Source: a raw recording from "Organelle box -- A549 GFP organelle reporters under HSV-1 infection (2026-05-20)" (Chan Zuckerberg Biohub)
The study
Live A549 human lung adenocarcinoma cells, each well carrying one of eight GFP-tagged organelle markers, were left uninfected or given mCherry-tagged herpes simplex virus 1 (HSV-1) at MOI 3 and imaged on a spinning-disk confocal.

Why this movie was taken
It is one of 16 infected-well fields with this marker, collected alongside 9 uninfected fields (well A5) for comparison; fields of one well may overlap and are not independent replicates. It was not selected for what it shows. Top left: GFP-tagged RPL36, a ribosome marker, as a maximum projection that may miss part of the cells' depth. Top right: label-free phase reconstructed from brightfield. Bottom left: the virus's mCherry, which fills infected cells. Bottom right: Hoechst (DNA). The last three are single planes. There are 8 frames, every 3 h from 0 to 21 h after virus was added; cells can move, divide or detach unseen between frames. Scale 0.349 µm per pixel. Fluorescence is shown reduced in size, with fixed contrast and gamma 0.7, and the brightest parts can saturate. Bleaching, drift and focus are not corrected.

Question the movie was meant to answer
Over 21 h after virus is added, what happens, if anything, to the ribosome marker, cell shape, viral mCherry and DNA stain, and how does this compare with uninfected cells?

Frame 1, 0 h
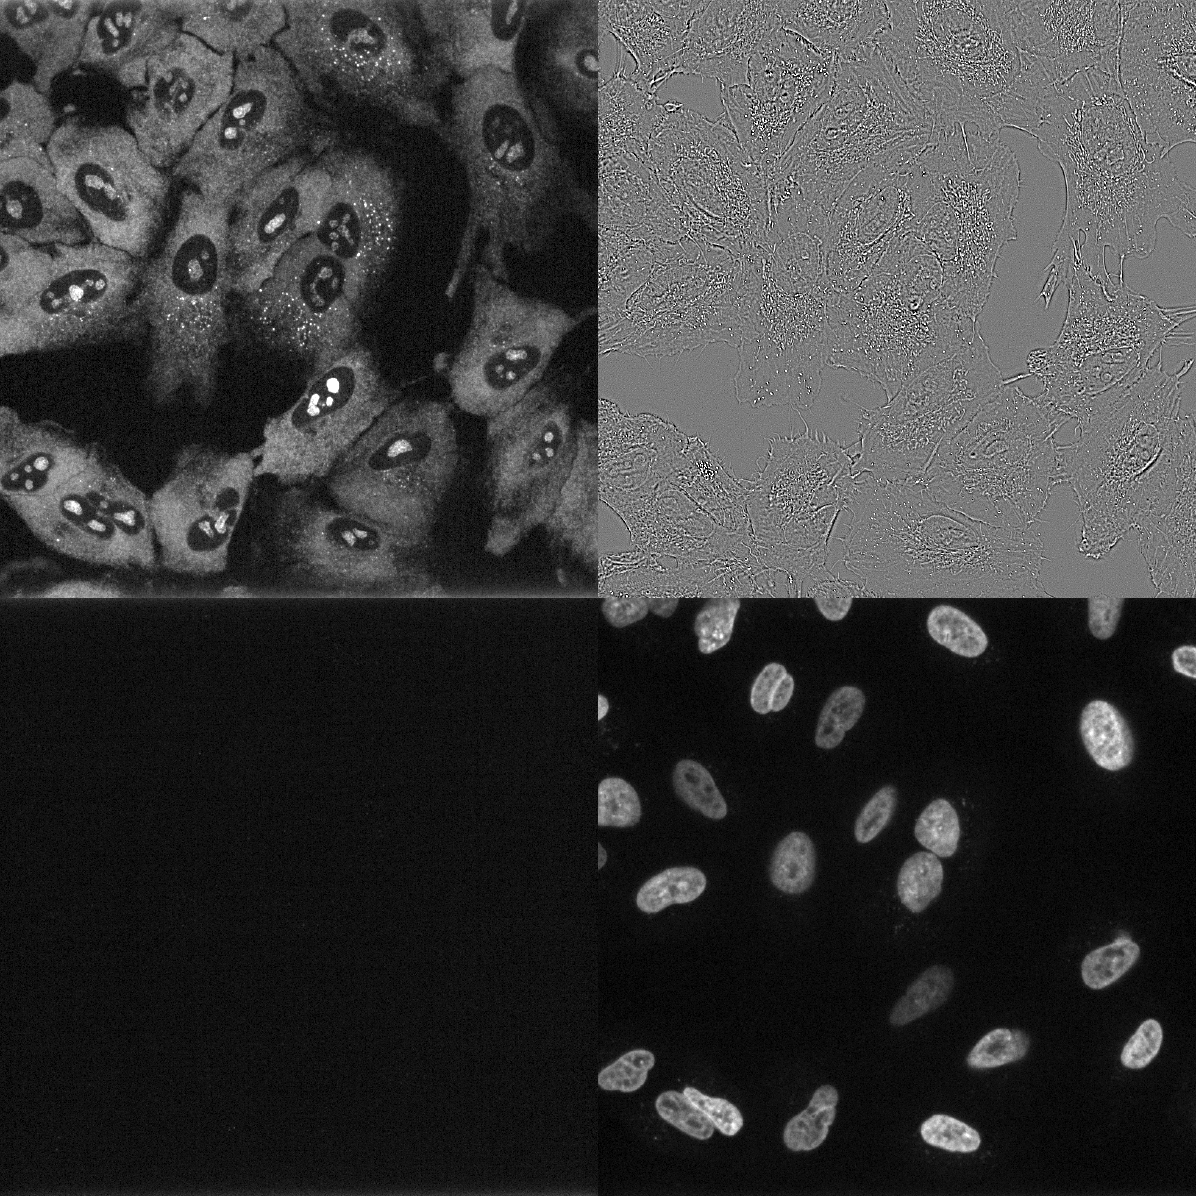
These A549 cells, a lung adenocarcinoma line, are building ribosomes at the moment virus is added. RPL36 is a protein of the large (60S) subunit: it is made in the cytoplasm, imported into the nucleus, assembled onto rRNA in nucleoli, and exported in pre-60S particles that join translating ribosomes. The GFP tag maps that route here, filling the cytoplasm diffusely, leaving the nucleoplasm dark and concentrating in one to several compact nucleoli per nucleus. The dark nucleoplasm suggests that free protein and subunits in transit are scarce compared with the two end pools. Nucleolar brightness differs widely between cells, probably reflecting tag expression or ribosome output. A few cells also carry cytoplasmic puncta, perhaps lysosomes or autofluorescent granules; the marker alone cannot tell.

The cells lie flat and spread, with thin protrusions bordering open gaps. Hoechst shows mostly smooth oval interphase nuclei with darker holes that match nucleoli, but a few are already creased or lobed, as some are in uninfected fields, so lobing alone will not mark infection. Viral mCherry is at background, as expected before viral genes are expressed, so this serves as the field's own baseline.

HSV-1 replicates in the nucleus yet depends on host ribosomes. In other work it marginates host chromatin, alters nucleoli and shuts off host protein synthesis, so the experiment asks whether RPL36 distribution, nuclear DNA and cell shape shift as mCherry appears.

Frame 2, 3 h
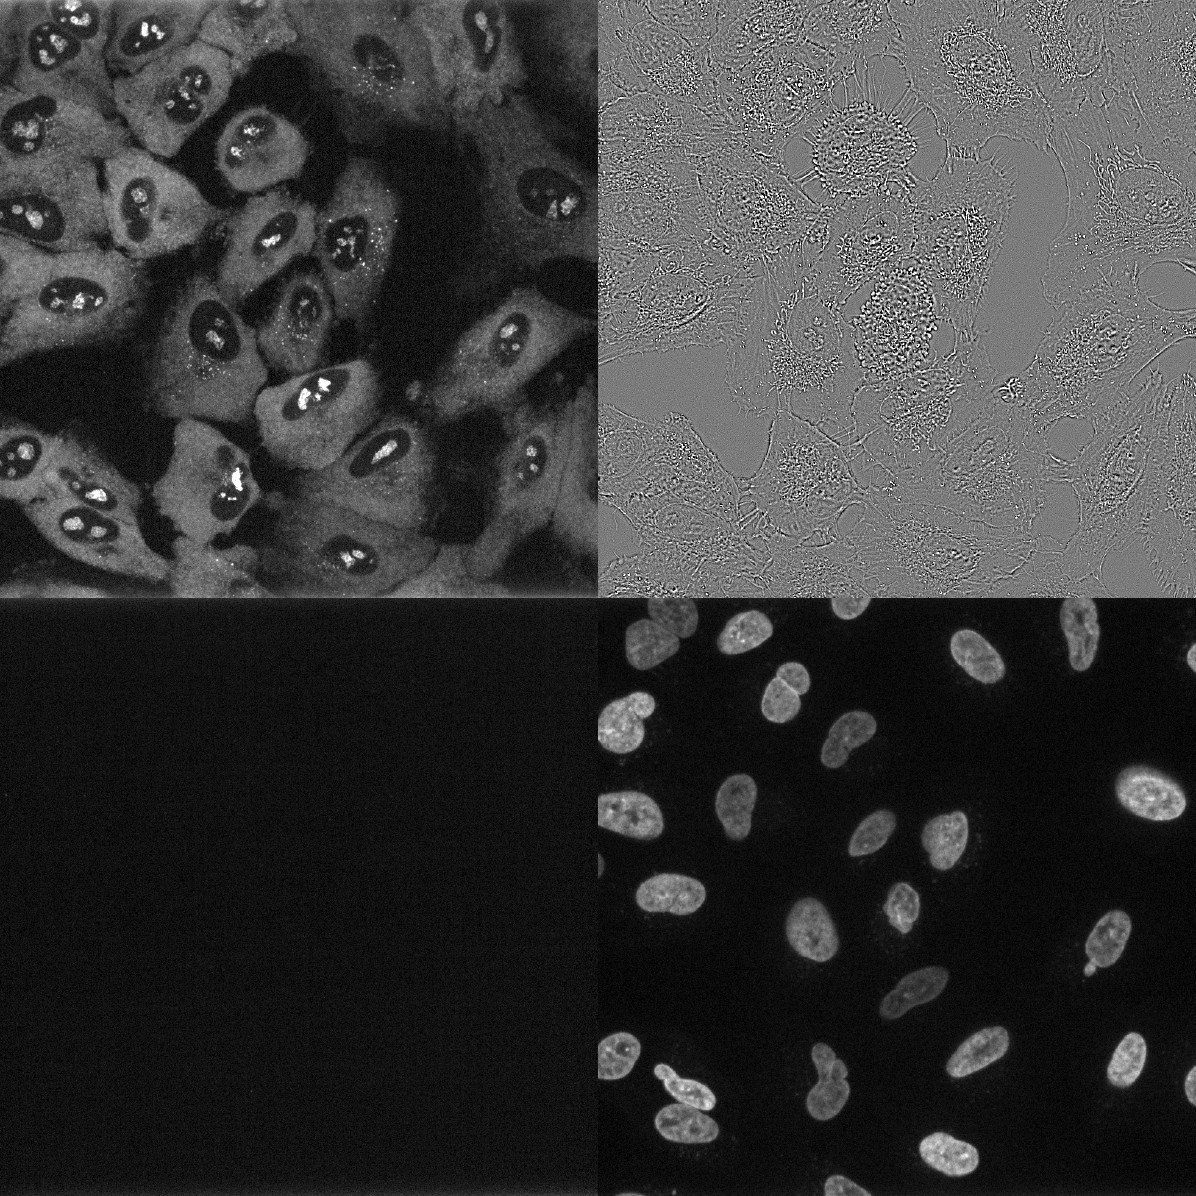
Some cells are pulling in their edges while the ribosome pathway keeps its basic layout. In the upper middle and centre, two spread cells have contracted into compact, textured bodies, the upper one still tethered by straight retraction fibres. This is not mitotic rounding: each keeps an interphase nucleus with RPL36 in nucleoli and dark nucleoplasm around them. Early viral or stress effects on adhesion and actin could be responsible, but so could ordinary motility. mCherry is still at background, so it cannot identify infected cells; the reporter lags viral entry and early gene expression.

In many cells, RPL36 nucleoli look lumpier, with bright grains inside formerly smoother bodies. Nucleoli in two uninfected fields become slightly smoother over the same 3 h, so this is probably early nucleolar reorganization or altered pre-60S assembly, although a focus difference is not excluded. Several nuclei are more lobed or budded, and the central contracted cell's nucleus is smaller and creased, probably as its cytoskeleton pulls in; the overall share of lobed nuclei is still within the uninfected range. Hoechst shows no clear chromatin margination. Cells here now cover slightly less of the field while uninfected cells spread to cover more, so the contraction fits infection, though in another infected field it had not begun by 3 h.

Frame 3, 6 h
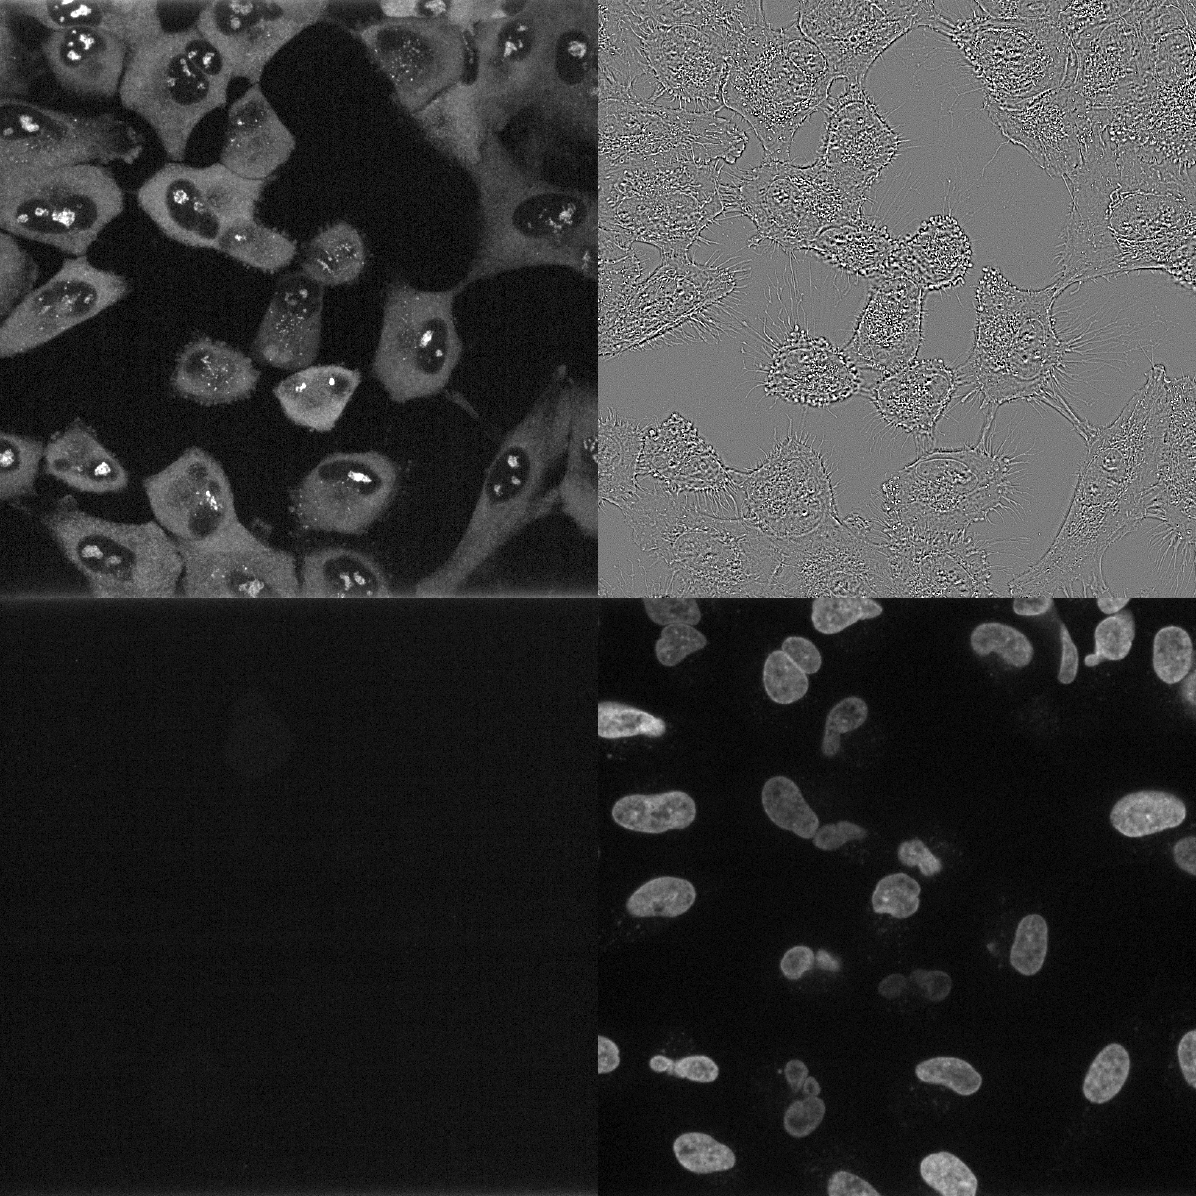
Contraction has spread from a few cells to much of the field. The central cells have pulled into small bodies trailing retraction fibres, widening the gaps, while several peripheral cells stay spread. The cells are probably losing adhesion as actomyosin tension pulls them in, an effect of HSV-1 in other work. Cells now cover a little over half the field, whereas in two uninfected fields they cover about 90%, so general culture stress alone is a poor explanation.

The first viral mCherry is just above background in one upper-middle cell, probably the one that had contracted by 3 h, with a still weaker trace in a lower-left cell. The upper-middle cell's RPL36 nucleoli have dimmed and its dark nucleoplasm is hard to see, suggesting less subunit assembly or cytoplasm overlying the nucleus in the projection. Several contracted cells carry RPL36 as scattered grains and short strands instead of compact nucleoli, favouring real nucleolar disruption over a focus change, although some grains may be cytoplasmic. Spread cells mostly keep large nucleoli.

Nuclei in contracted cells are smaller, creased or split into lobes, probably deformed by the shrinking cell. Hoechst still shows no clear margination. Most contracted cells lack mCherry, so shape change may precede detectable reporter.

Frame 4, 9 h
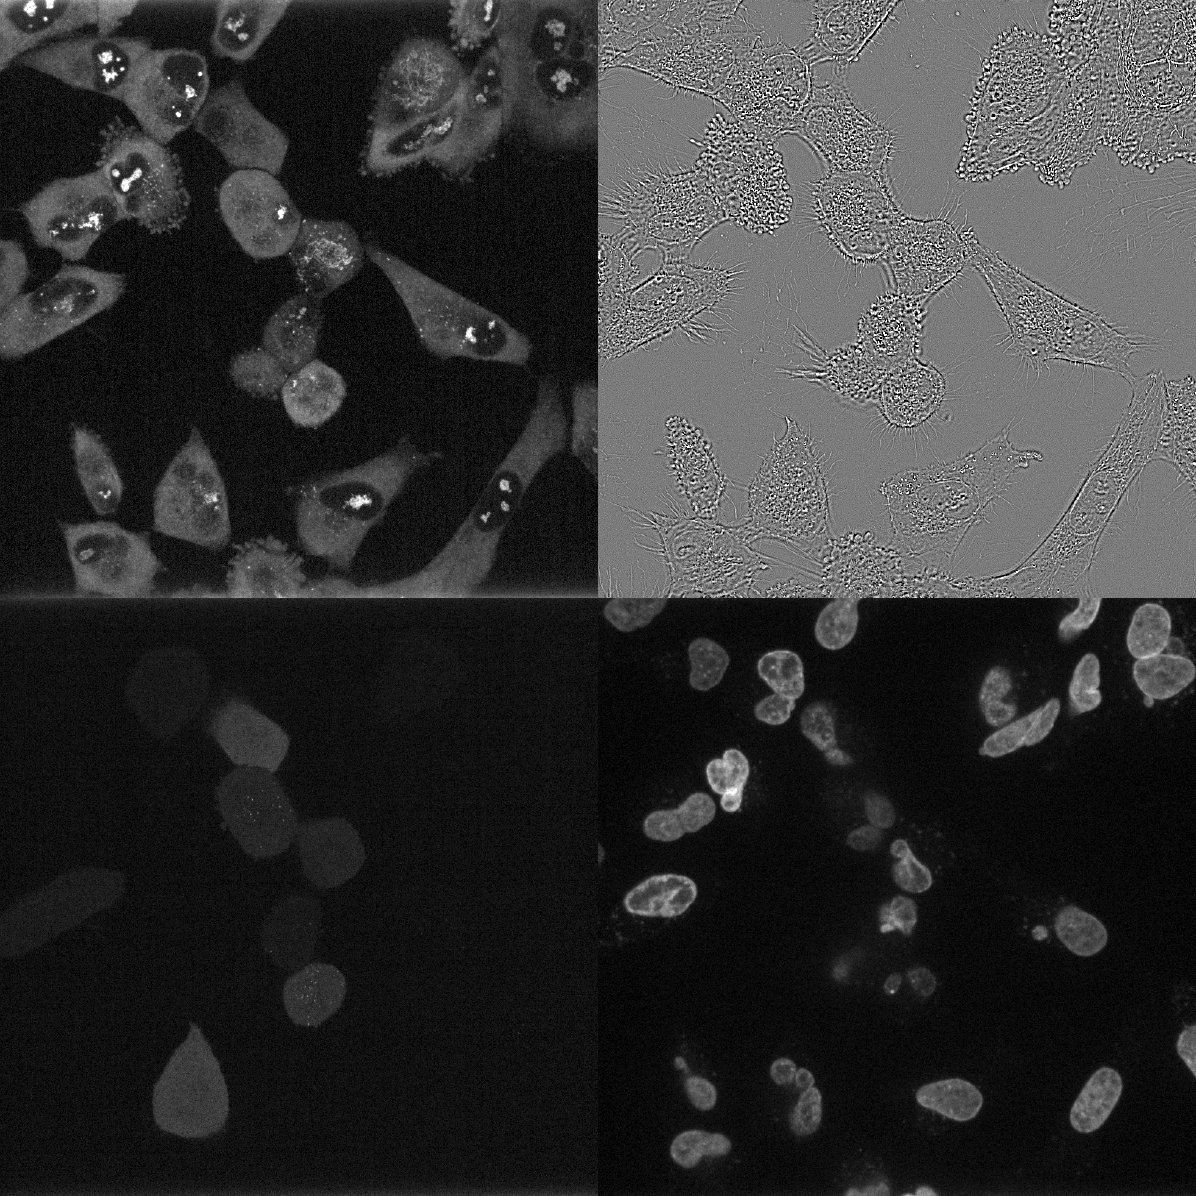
Viral gene expression is now well under way: mCherry fills nine cells to very different levels, brightest in the upper-middle cell and the teardrop-shaped cell at lower left and barely detectable in two others. Cells probably differ in how much virus they took up and when expression began.

Nuclei are being reorganized too. In the dim-mCherry elongated cell at the left edge and another at upper left, Hoechst has gathered into a rim and strands around dark spaces, the first clear chromatin margination here. Expanding viral replication compartments probably push host DNA aside, though nothing labels them directly.

RPL36 fits a disturbed ribosome pathway: the upper-middle cell has no distinct nucleoli. Two others, at upper right and right of centre, the former with barely detectable mCherry, carry RPL36 as a meshwork of grains that lies largely beside the Hoechst-stained nucleus. This may be cytoplasmic material, or nuclear material above or below the DNA plane, so it is not by itself evidence of a nucleolus dispersing through the nucleus. mCherry-negative spread cells keep compact nucleoli.

Contraction continues, but one blebby upper-left cell has condensed, lobed chromatin, bright nucleoli and no detectable mCherry, so stress or early infection remains possible.

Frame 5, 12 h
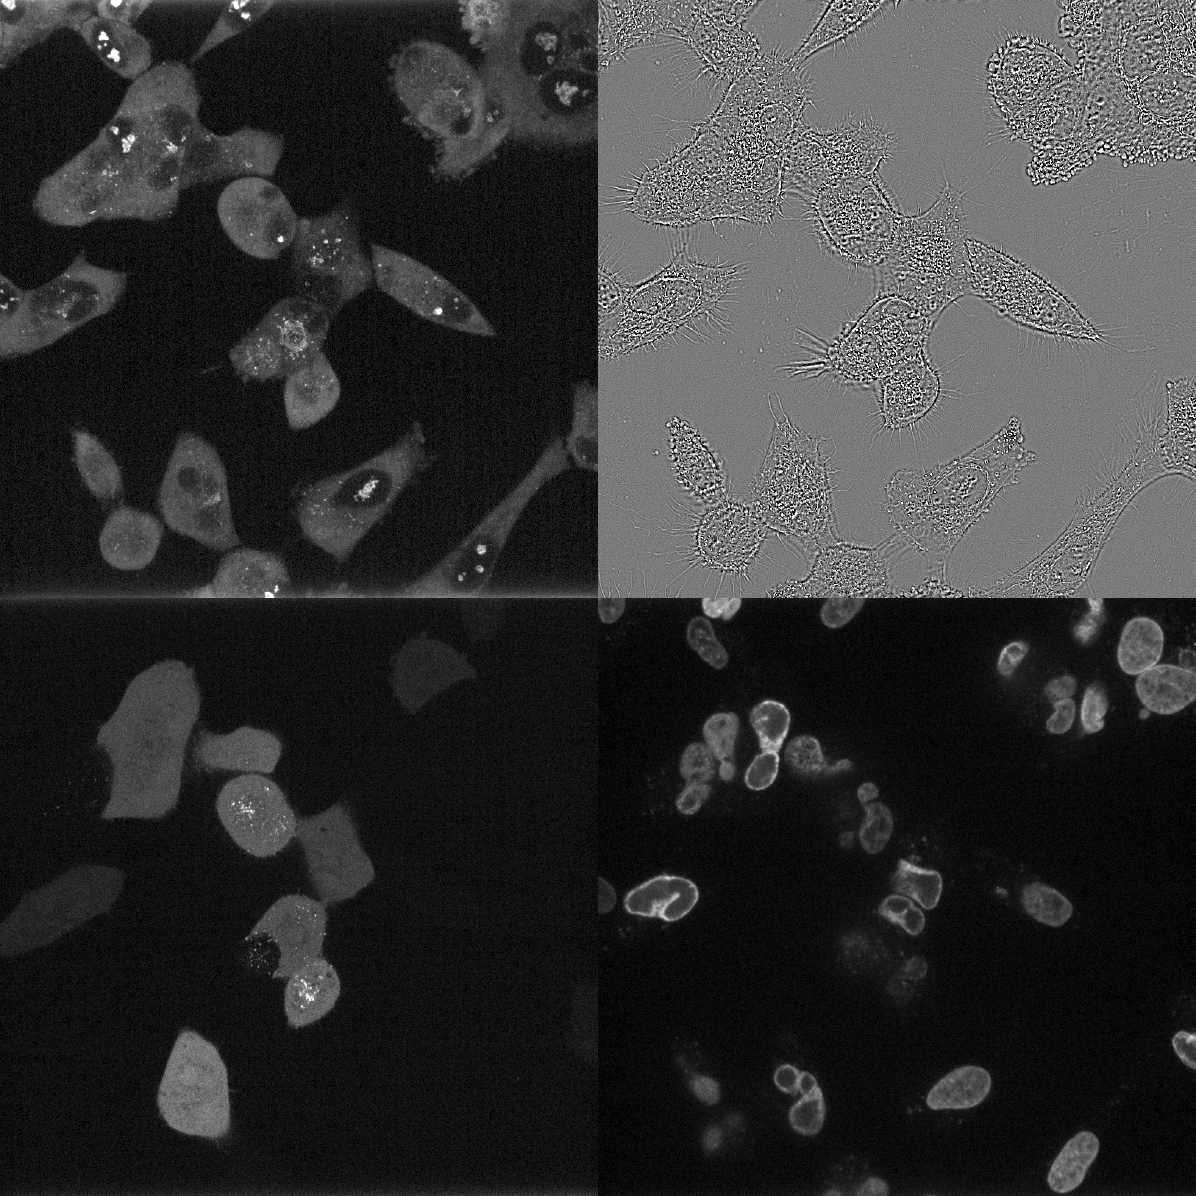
HSV-1 gene expression is rising, chromatin margination is spreading, and infected cells are probably beginning to fuse. mCherry is brighter in most cells that already had it, and the large upper-left cell has gone from barely detectable to clearly filled. It has also grown: the blebby neighbour seen at 9 h is gone, and a nucleus with the same bright nucleoli now lies inside the mCherry-filled body with no boundary around it. Fusion by viral glycoproteins would explain this, although the neighbour could have respread and gained its own reporter.

In that body's other two nuclear lobes and in two central nuclei, Hoechst now forms a thin shell around a dark interior. The left-edge cell's strands have resolved into a rim with one inward fold, yet its mCherry stays dim, so reporter level does not set margination. Enlarging viral replication compartments probably displace host DNA.

RPL36 is scattered or faint in many infected nuclei, suggesting disrupted subunit assembly. In one central cell it forms a ring of grains beside the nucleus, perhaps gathered cytoplasmic material. The spindle-shaped cell right of centre contracts and its nucleoli shrink to one bright dot without detectable mCherry: early infection or stress.

Two infected cells gather bright mCherry puncta, perhaps viral assemblies or aggregates. Fainter puncta over neighbours lacking clear diffuse mCherry could be transferred virus or debris.

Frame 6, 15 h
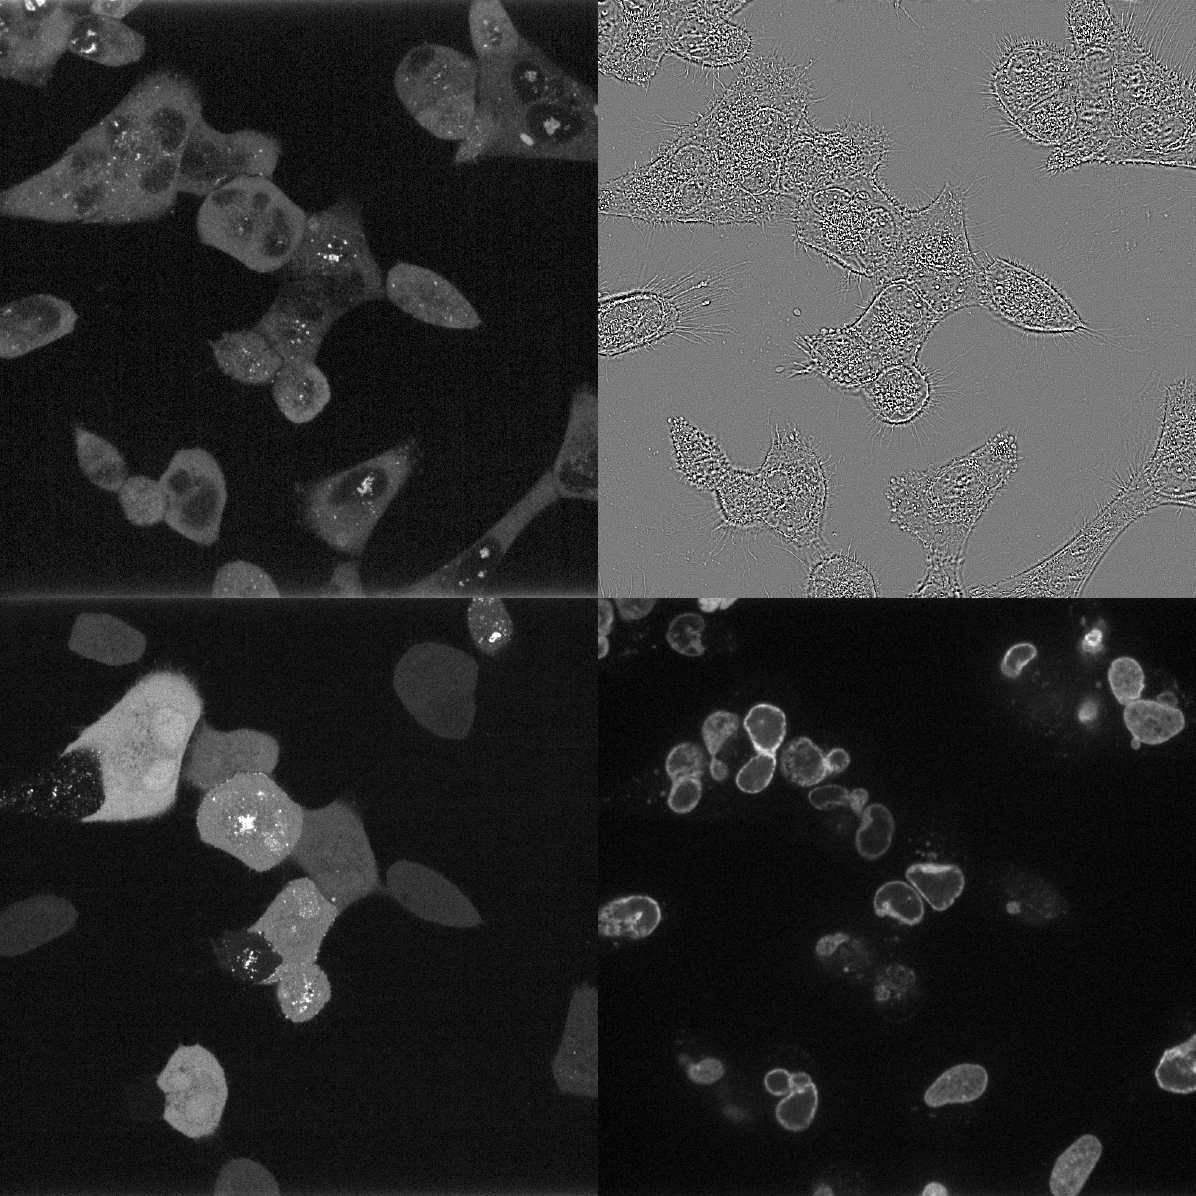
HSV-1 expression is reaching more cells, and host nuclear reorganization deepens. mCherry appears in several previously negative cells, including the spindle-shaped one right of centre, which favours early infection as the reason it contracted by 12 h. Its bright nucleolar dot is not visible now, but the nucleus is also mostly missing from the Hoechst plane, so the cell has probably changed depth and neither nucleolar loss nor chromatin can be judged.

In the large upper-left body, mCherry has brightened strongly and is enriched inside two nuclear lobes whose Hoechst forms a shell, while RPL36 is low there with no clear nucleoli. Replication compartments probably fill these interiors, and subunit assembly seems disrupted. The third nucleus, probably brought in by fusion, has now lost its large nucleolar clumps for scattered grains, so nucleolar break-up follows within about 3 h of its sharing this cytoplasm. The neighbour without clear diffuse mCherry carries more puncta, perhaps viral particles or debris. In the rounded cell just below the upper-middle one, puncta have gathered into a bright cluster, possibly a viral assembly site.

Cells at upper and lower right without mCherry keep compact nucleoli and smooth nuclei. The left-edge cell draws in its free end, but others stay spread, so rounding is not uniform.

